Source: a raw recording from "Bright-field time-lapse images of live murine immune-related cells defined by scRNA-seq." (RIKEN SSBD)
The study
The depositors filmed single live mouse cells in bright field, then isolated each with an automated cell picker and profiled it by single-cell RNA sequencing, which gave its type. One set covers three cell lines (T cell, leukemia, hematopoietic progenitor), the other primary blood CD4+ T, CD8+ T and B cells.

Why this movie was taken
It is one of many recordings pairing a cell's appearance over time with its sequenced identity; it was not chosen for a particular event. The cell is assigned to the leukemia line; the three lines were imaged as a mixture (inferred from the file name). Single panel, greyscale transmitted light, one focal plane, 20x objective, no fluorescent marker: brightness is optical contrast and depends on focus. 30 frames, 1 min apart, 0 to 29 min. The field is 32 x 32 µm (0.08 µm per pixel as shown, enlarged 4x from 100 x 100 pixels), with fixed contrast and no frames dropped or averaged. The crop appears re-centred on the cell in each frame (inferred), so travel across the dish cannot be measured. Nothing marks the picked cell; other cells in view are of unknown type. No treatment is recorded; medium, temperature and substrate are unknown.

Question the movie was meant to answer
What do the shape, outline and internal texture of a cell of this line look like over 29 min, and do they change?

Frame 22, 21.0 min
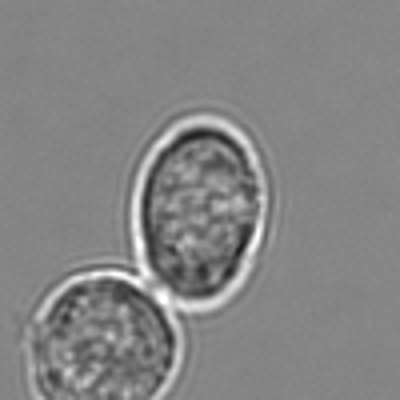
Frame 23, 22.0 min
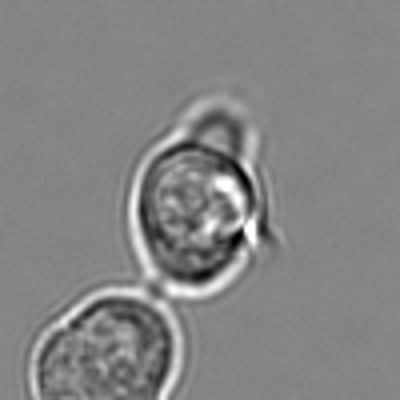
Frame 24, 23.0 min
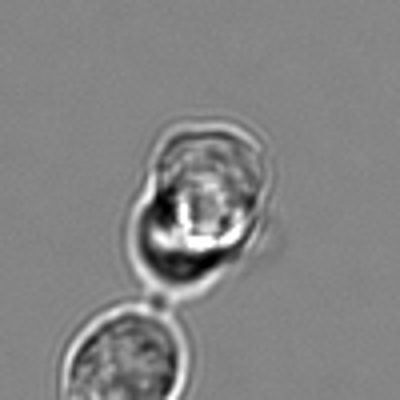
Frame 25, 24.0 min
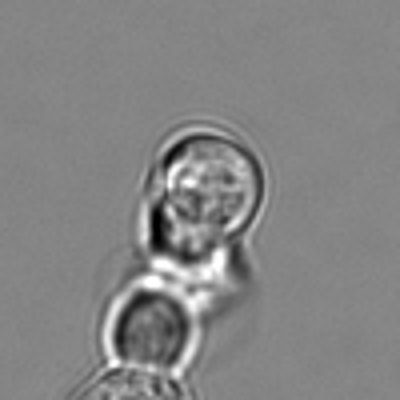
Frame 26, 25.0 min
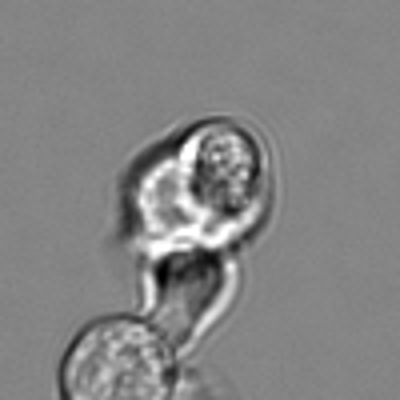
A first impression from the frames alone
A third, already polarised cell may have crawled over or under the central cell and taken over the tracked crop. Seen: at 21 min the central cell is a smooth ellipse. At 22 min a defocused smooth cap about 4-5 µm wide lies behind its free end, a spike stands on one flank, and a second contour joins the two outside a still continuous granular body. The cap is about as wide as the knobs seen from 26-29 min. The notes describe other cells of this line with a smooth knob and a spiky opposite end. Inference: cap plus spike could be the two ends of one such cell, about 8-9 µm apart, lying at another depth. My notes doubted this because no cell was approaching at 21 min, but the free margin is only about 10-11 µm. A fast leukocyte could cross most of that in a minute, or arrive from above the focal plane. If so, the early rounded pair may not include the leukemia cell, and the shape change would be a change of cell. One cell raising a lobe out of focus remains possible.

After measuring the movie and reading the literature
One cell probably reshaped; third cell not needed
In one recording, a rounded mouse leukemia-line cell that suddenly seems to have a second cell behind it is most likely a single cell pushing out a lobe, because its main body shrinks as the lobe appears and its overall outline does not grow.

The deciding evidence, the uncropped field and tracking coordinates, is unavailable. What follows is one event in one movie.

The first reader saw a defocused cap and spike appear on a smooth rounded cell within a minute and asked whether a third, polarised cell had crawled over or under it and captured the crop. The features are real: the cap's halo is weak and shallow beside a sharp body edge.

A visiting cell should leave the first body unchanged and enlarge the joint outline unless it stacks exactly. Instead the body fell from 100.2 to 80.8 um2, below all 22 earlier frames, about 3.5 times the usual scatter. The outline, cap and spike included, was 169.0 um2 after 170.5, and flat at four thresholds; a cruder cut gave 182. I then overlaid 90 silhouettes from three leukemia-line cells on the earlier outline, each in its best-hidden position: 0 of 90 fitted within 169 and 5 of 90 within 182. Stacking is therefore possible only for a small, well-aligned cell.

A lone cell can look like this. In plate12_56 an elongated cell becomes a refractile ball with a defocused cap within a minute; its body falls from 80.5 to 49.7 um2 and its outline does not grow. Plate13_62 shows similar overlapping contours repeatedly. Three of three other leukemia movies show a knob or tail opposite a spiky end; one T-cell and one progenitor movie do not, though the progenitor shows faint defocused contours. No other movie shows a rounded pair converting, so the full event is unrepeated.

The last frames hold two knobs and two bodies, and the lower cell seems to form its own knob, which one intruder would not explain; its body is partly outside the crop.

Evidence on the other side remains. For 21 min the pair is round and granular, more like the progenitor movie than any of three leukemia movies. Frames at 23-26 min are ambiguous. By 27 min the crop is centred on the upper knob, so the tracked object shifted, within one cell or between cells. My search for an approaching cell failed its control. I give a change of cell 9%.

That one cell changed shape is the better-supported reading; what triggered it, and whether the pair are recent sisters, is untested. The record reports no such event and no source paper was found. Spontaneous polarisation with a uropod is known in leukemic cells (nearest: PMC7010256; also PMC9763939), and tracking errors at clusters and focus changes are known (PMC6397148). Little is left as new.

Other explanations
1. A third polarised cell stacks over or under and the crop switches (about 9%). For: defocused cap, double contour, progenitor-like early look, late off-centre crop, 5 of 90 simulated overlays within 182 um2. Against: body shrinks, silhouette does not grow (0 of 90 within 169), only two knobs and two bodies at 27-29 min, one original cell must leave unseen, and the lower knob needs a second explanation.
2. Focus change alone (about 2%). For: body area varies with focus (frame 16: 90 um2). Against: the lower cell stays sharp in frame 23 and the new structures develop further.
3. Dying or bleb-shedding cell (about 4%). Against: both cells end with granular bodies and knobs; viability not tested.
Side lead, not claimed: recent sister cells. Bodies about 106 and 94 um2 against 134 (one progenitor cell) and 132 (one T cell), and a thin bridge at 22-23 min. No division is seen and no leukemia-line size control was made (polarised 12_56 outlines are smaller, 73-81 um2), which weakens it.

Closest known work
Nearest: PMC7010256 (opened): some human CLL cells spontaneously take a polarised shape with leading edge and uropod, filmed every 110 s. Same: leukemic cells switching between spherical and polarised populations. Differs: human primary cells, population counts. Left over here: one joined pair changing within minutes, a detail rather than a new kind.
PMC9763939 (opened): human CLL/MCL lines with uropods, variable shape and clusters under confinement.
PMC6397148 (opened): bright-field label-free tracking fails when clusters are mismatched or cells leave focus by spreading; covers the proposed error as a general problem, in neutrophils.
PMC11809811 (opened): motile T cells are prone to misidentification as shape changes between frames.
PMC11081631 (opened): related picking system, different cells.

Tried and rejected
Background search for an intruder: failed its positive control. Watershed from frame 25 merges the lower knob with the upper complex; straight cuts gave 134.4 and 131.6 um2 for frames 25-26 but drop overlapped parts, so are not used as evidence. The highest threshold breaks up frames 18-19 (52.6, 46.8 um2), a segmentation failure; frames 22-24 are intact. Texture was not used to assign type: one progenitor and one T-cell movie are too few. Travel is lost to re-centring. No frames were averaged or dropped; excerpting matters because the 32 um crop hides cells outside it and can move with the detected object. Display scaling and enlargement cannot create the cap.

